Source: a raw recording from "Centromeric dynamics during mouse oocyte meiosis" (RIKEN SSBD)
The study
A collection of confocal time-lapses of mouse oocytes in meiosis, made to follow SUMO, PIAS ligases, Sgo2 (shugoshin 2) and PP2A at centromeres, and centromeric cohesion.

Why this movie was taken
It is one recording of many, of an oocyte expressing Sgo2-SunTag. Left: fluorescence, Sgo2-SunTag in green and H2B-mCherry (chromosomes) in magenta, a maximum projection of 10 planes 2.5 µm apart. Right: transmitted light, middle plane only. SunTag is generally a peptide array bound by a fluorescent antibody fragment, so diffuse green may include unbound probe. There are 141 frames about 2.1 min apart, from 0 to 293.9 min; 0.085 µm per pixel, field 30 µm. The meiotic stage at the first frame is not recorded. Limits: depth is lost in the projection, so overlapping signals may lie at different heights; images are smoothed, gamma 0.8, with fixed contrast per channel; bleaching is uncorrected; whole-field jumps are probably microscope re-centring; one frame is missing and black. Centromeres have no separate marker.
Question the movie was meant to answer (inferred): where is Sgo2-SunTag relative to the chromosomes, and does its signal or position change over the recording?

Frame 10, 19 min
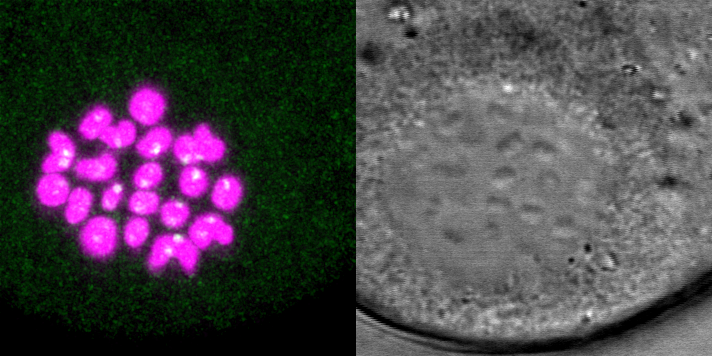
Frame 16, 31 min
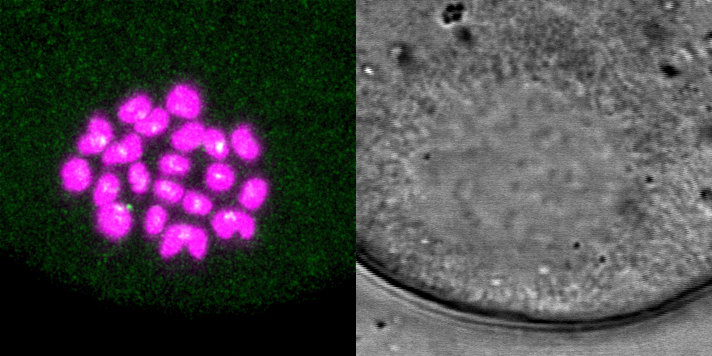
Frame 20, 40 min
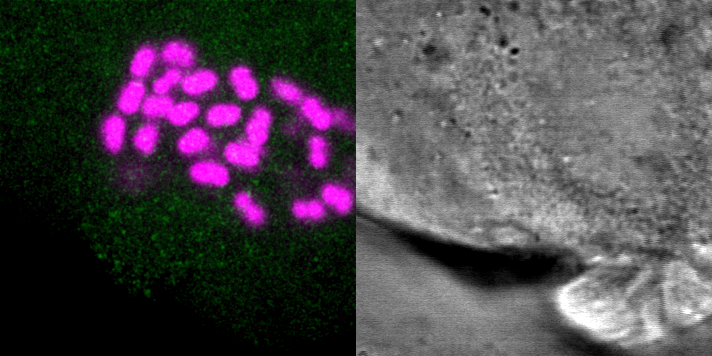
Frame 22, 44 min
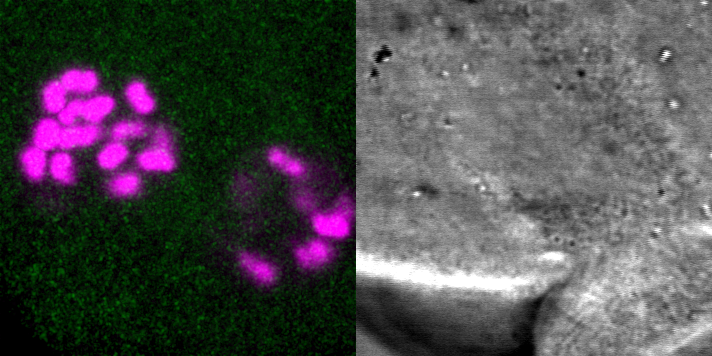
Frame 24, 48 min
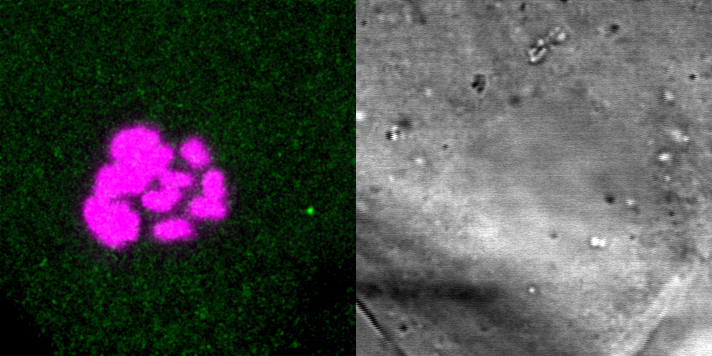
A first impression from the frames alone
Sgo2 starts to leave before the homolog sets visibly part. Seen: at 34 min about 20 bodies are still in one group, slimmer and some cleft, while the brightest Sgo2-SunTag foci have fallen by about a quarter. Foci are sparse at 36 min, when bivalents appear to split, and essentially gone by 38-40 min. Diffuse signal holds and the off-chromosome speck is still detected, so general probe loss is unlikely. Known: Sgo2-PP2A is needed to protect centromeric Rec8 when separase cleaves arm cohesin. Inference: removal may begin with APC/C activation and overlap cohesin cleavage, leaving a narrow protection window. Protection would then depend on residual Sgo2, on PP2A that stays, or on Rec8 already dephosphorylated. Tilting chromosomes and 2.5 µm planes could produce part of the early dimming.

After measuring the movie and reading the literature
Chromosome-glue protector fades as anaphase I begins
In three of three mouse egg cells where it could be seen, the tagged protein that shields the last links between sister chromatids began to dim by the last frame or two (2-4 minutes) before paired chromosomes visibly came apart, and was nearly gone within about 6 minutes of their parting; only one of the three shows the head start cleanly.

What cannot be tested here comes first: these movies carry no separase, Rec8, PP2A or constant centromere signal, and no perturbation, so cause and any change in protection are open. Sgo2-PP2A shields centromeric Rec8 while separase cuts arm cohesin (established). The question is when Sgo2 goes.

In L7, Sgo2-SunTag is steady for 13 frames, then its summed excess falls to 83% at 27 min, 63% at 31, 43% at 34 and 16% at 40. A threshold-free measure gives a smaller early fall, to 78% at 31 min and 59% at 34. Diffuse green does not fall and H2B falls at most 10% over this time. The reader's dimming is real and starts earlier than stated. The count of chromosome bodies rises only at 34-36 min, but L7 is viewed down the spindle, so homologs could already have parted along the line of sight.

L8 gives a side view. Focus contrast is 101% at frame 113 and 75% at 114; bodies go from 13 to 17 and jump to 30 at 115. Foci are at 55% at 116 and 21% at 117. The step at 114 survives correction for area, shape, H2B level and sharpness. No baseline frame of 112 is as low after that correction. The lead is a single 2-min frame, and bodies creep up slightly beforehand, so simultaneous onset is not excluded.

L14 agrees only weakly. Its foci fall at frames 16-17 with bodies unchanged and split at 18, but its baseline dips equally at frames 10-11. L5 shows no foci.

So loss at anaphase I is seen in 3 of 3 measurable oocytes, and a clean head start in 1. When bodies multiply, about two thirds of focus contrast remains in L8 and L14 and about a quarter in L7. The movies therefore do not show centromeres unprotected. Could the projection have made this? Depth sampling and chromosome thinning can dim foci and probably add to the fall after the split, when H2B also drops by a fifth in L8; they do not easily explain L8 frame 114 or near-complete loss. Averaging over foci hides differences between centromeres.

Most of this is known. A fluorescent SGO2 reporter is destroyed through APC/C motifs in the last 30 min before polar body extrusion, when separase is active (PMC12017502). What remains new is the frame-by-frame order against homolog splitting. Fixed oocytes kept SGOL2 near kinetochores to telophase I (PMC8629431), so tagged protein may miss a remaining pool. The likely source paper could not be opened.

Verdict: a real, repeating fall; a head start of about one frame, cleanly in one oocyte; the 'narrow window' untested.

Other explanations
1. Tilt, thinning or depth sampling in the projection. For: H2B falls 20% at the split in L8, planes are 2.5 um apart, L7 tilts at frame 17, L14 baseline dips similarly at 10-11. Against: in L8 the first drop survives regression on area, shape, H2B level and sharpness (z -4.2 to -4.8); in L7 it precedes any change in body count. Explains most of the early step: 0.15; contributes to it in L14: likely.
2. Homologs were already parting unseen (below resolution, or along z in L7), so the events are simultaneous. For: L7 is end-on; L8 bodies creep up to 17 at frame 114 and are slimmer; sampling is 2.1 min. Against: L8 extent along the axis has not grown at 114. Probability 0.35. It changes 'before', not the loss.
3. Bleaching or general probe loss. Against: flat diffuse green, persistent speck, long plateaus, foci return in meiosis II. Below 0.03.
4. Release into cytoplasm rather than destruction: diffuse green rises 5-14% in L7 but includes unbound probe, and falls to 0.75-0.86 in L8 at 116-117. Cannot tell.

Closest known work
Nearest: PMC12017502 (Wetherall 2025; opened). Same: live exogenous SGO2 in mouse oocytes is destroyed late in meiosis I through APC/C motifs, within the same final 30 min as separase activity. Differs: traces are aligned to polar body extrusion. What is left as new: centromeric foci timed frame by frame against homolog splitting, cleanly in one oocyte.
PMC8629431 (Ogushi 2021; opened): SGOL2 by immunofluorescence is maximal beside kinetochores 'from MI to TI'; this contrasts with the near-complete tagged-Sgo2 loss here.
PMC12436617 (opened): undetectable Sgo2 or SUMO may maintain cohesion across MI-MII.
PMC8013787 (opened): APC/C-dependent Sgo1-PP2A removal at yeast anaphase II; different division and protein.
PMC2652116 (abstract only): SGO2 among centromeric proteins of mouse spermatocytes reported undetected in anaphase/telophase I.
PMC9656630, PMC7617652 (opened): background; no timing of loss in the passages read.

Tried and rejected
Top-10 brightness alone was rejected as main measure (peaks depend on plane sampling). A fixed focus threshold can exaggerate dimming, so three thresholds and a threshold-free contrast were added; the early fall remains but is smaller in L7 (0.88-0.78 at frames 14-16). Median H2B was not used in L7 (about 45% of mask pixels saturated), and H2B sums are likewise partly saturated. The regression control was run only in L8, since L7 and L14 have too few baseline frames. Bleaching, green saturation, re-centring and probe loss do not explain the fall. L5 was set aside (no foci). Foci spread along the axis is unreliable from L8 frame 116-117.

